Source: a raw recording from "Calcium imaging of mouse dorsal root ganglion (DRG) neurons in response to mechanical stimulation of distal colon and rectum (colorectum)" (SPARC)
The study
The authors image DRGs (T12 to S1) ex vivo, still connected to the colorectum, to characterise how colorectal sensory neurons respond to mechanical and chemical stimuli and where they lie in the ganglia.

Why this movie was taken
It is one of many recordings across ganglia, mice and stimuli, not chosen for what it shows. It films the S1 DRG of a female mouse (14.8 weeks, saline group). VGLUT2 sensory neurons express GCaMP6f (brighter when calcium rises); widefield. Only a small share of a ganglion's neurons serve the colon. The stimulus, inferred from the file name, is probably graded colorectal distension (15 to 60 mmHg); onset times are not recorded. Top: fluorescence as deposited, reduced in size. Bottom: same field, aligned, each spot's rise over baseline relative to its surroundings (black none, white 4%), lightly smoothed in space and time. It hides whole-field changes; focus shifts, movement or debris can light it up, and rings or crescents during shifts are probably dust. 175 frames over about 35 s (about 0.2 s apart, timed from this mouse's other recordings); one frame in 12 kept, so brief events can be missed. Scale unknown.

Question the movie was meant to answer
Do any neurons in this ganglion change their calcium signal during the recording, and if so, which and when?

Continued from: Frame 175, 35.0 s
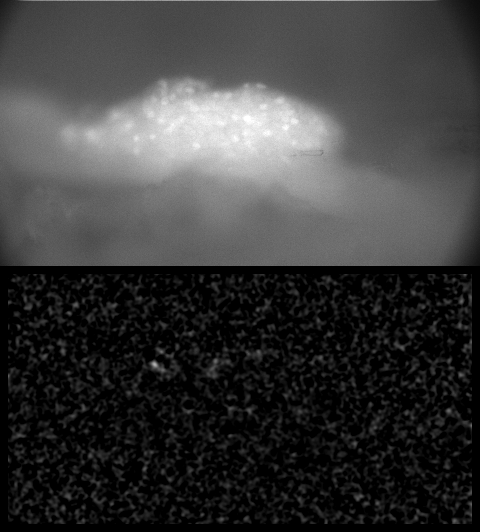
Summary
This S1 ganglion holds sensory neuron somata. Spikes from their peripheral endings, or arising within the cells, can invade the soma and admit calcium, which GCaMP6f reports until pumps and buffers clear it. Most somata showed no detectable change, but two neurons did.

The ganglion shifted four times, each farther than the last, at about 5.0, 11.4, 17.9 and 24.4 s, and moved back after about five seconds. This fits distension in 5 s steps of 15, 30, 45 and 60 mmHg, as in earlier work with this preparation (PMC6513768), pulling on the attached tissue. The timing is inferred, not recorded.

The second neuron, low on one flank, fired in every displacement: about 5.2 to 7.4 s with small rises near 8.2 and 9.9 s; 11.5 to 13.7 s with rises near 14.3 and 15.3 s; 18.1 s, 19.1 s and a burst peaking at 20.5 s; and bursts near 25.0, 26.9 and 28.6 s. It was at baseline before, between and after them. The first neuron, in the upper ganglion, was up from the start, fading by about 5 s, rose modestly near 5.5 s, then held a long elevation from about 9.1 s that tapered away by 19.5 s.

Many somata brightened together at about 18.3 to 22.5 s and 24.5 to 29.5 s. Cell-free areas joined in, so this is displacement or refocusing.

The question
Yes, at least two neurons change their calcium. Both are up at 13.7 s, the second less so, and the first alone at 0.0 s. Their signals stay compact, recur in place and rise and fall while the tissue is held still, which movement would not produce. The second lacks a distinct bright soma, so it is probably dim or deep.

The second is probably evoked by distension: its onsets follow all four shifts within about half a second. The first is probably not, since its activity follows no shift consistently.

Two candidates remain unconfirmed: a mid-ganglion spot (17.1 to about 19 s) and a low spot near the second neuron (about 22.3 to 25 s). Both keep their place in the tissue and rise between shift onsets. A late upper-margin spot (about 31 to 35 s) is probably movement. The shared pattern at 29.4 s is movement, which could hide real responses.

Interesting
1. The second neuron answers even the smallest step, which would make it a low-threshold muscular afferent, a class forming about a third of colorectal afferents in S1 (PMC6513768). It was flat in a separate recording of this ganglion during luminal shear, which also fits. Confidence is moderate to good. Logged pressure, repeated distensions, and pulling the nerve without inflating the gut would exclude direct traction on its axon.

2. It bursts within each step rather than tracking pressure: its largest rise came in the second step, and in the third it fell silent about a second before release. Adaptation, or gut wall contractions that change local tension, could explain this; focus changes make amplitudes across steps uncertain. Recording luminal pressure or wall movement alongside the soma would test it.

3. The first neuron's calcium falls over several seconds, whereas the second clears most of its load in about 0.8 to 1 s. Spontaneous firing that slows is my preferred explanation, since DRG somata usually recover within 1 to 2 s (PMC6513768); slower clearance is possible. Confidence is moderate. Matched electrically evoked spikes in both cells would test clearance, and cutting the peripheral nerve would show whether its firing starts at the endings.

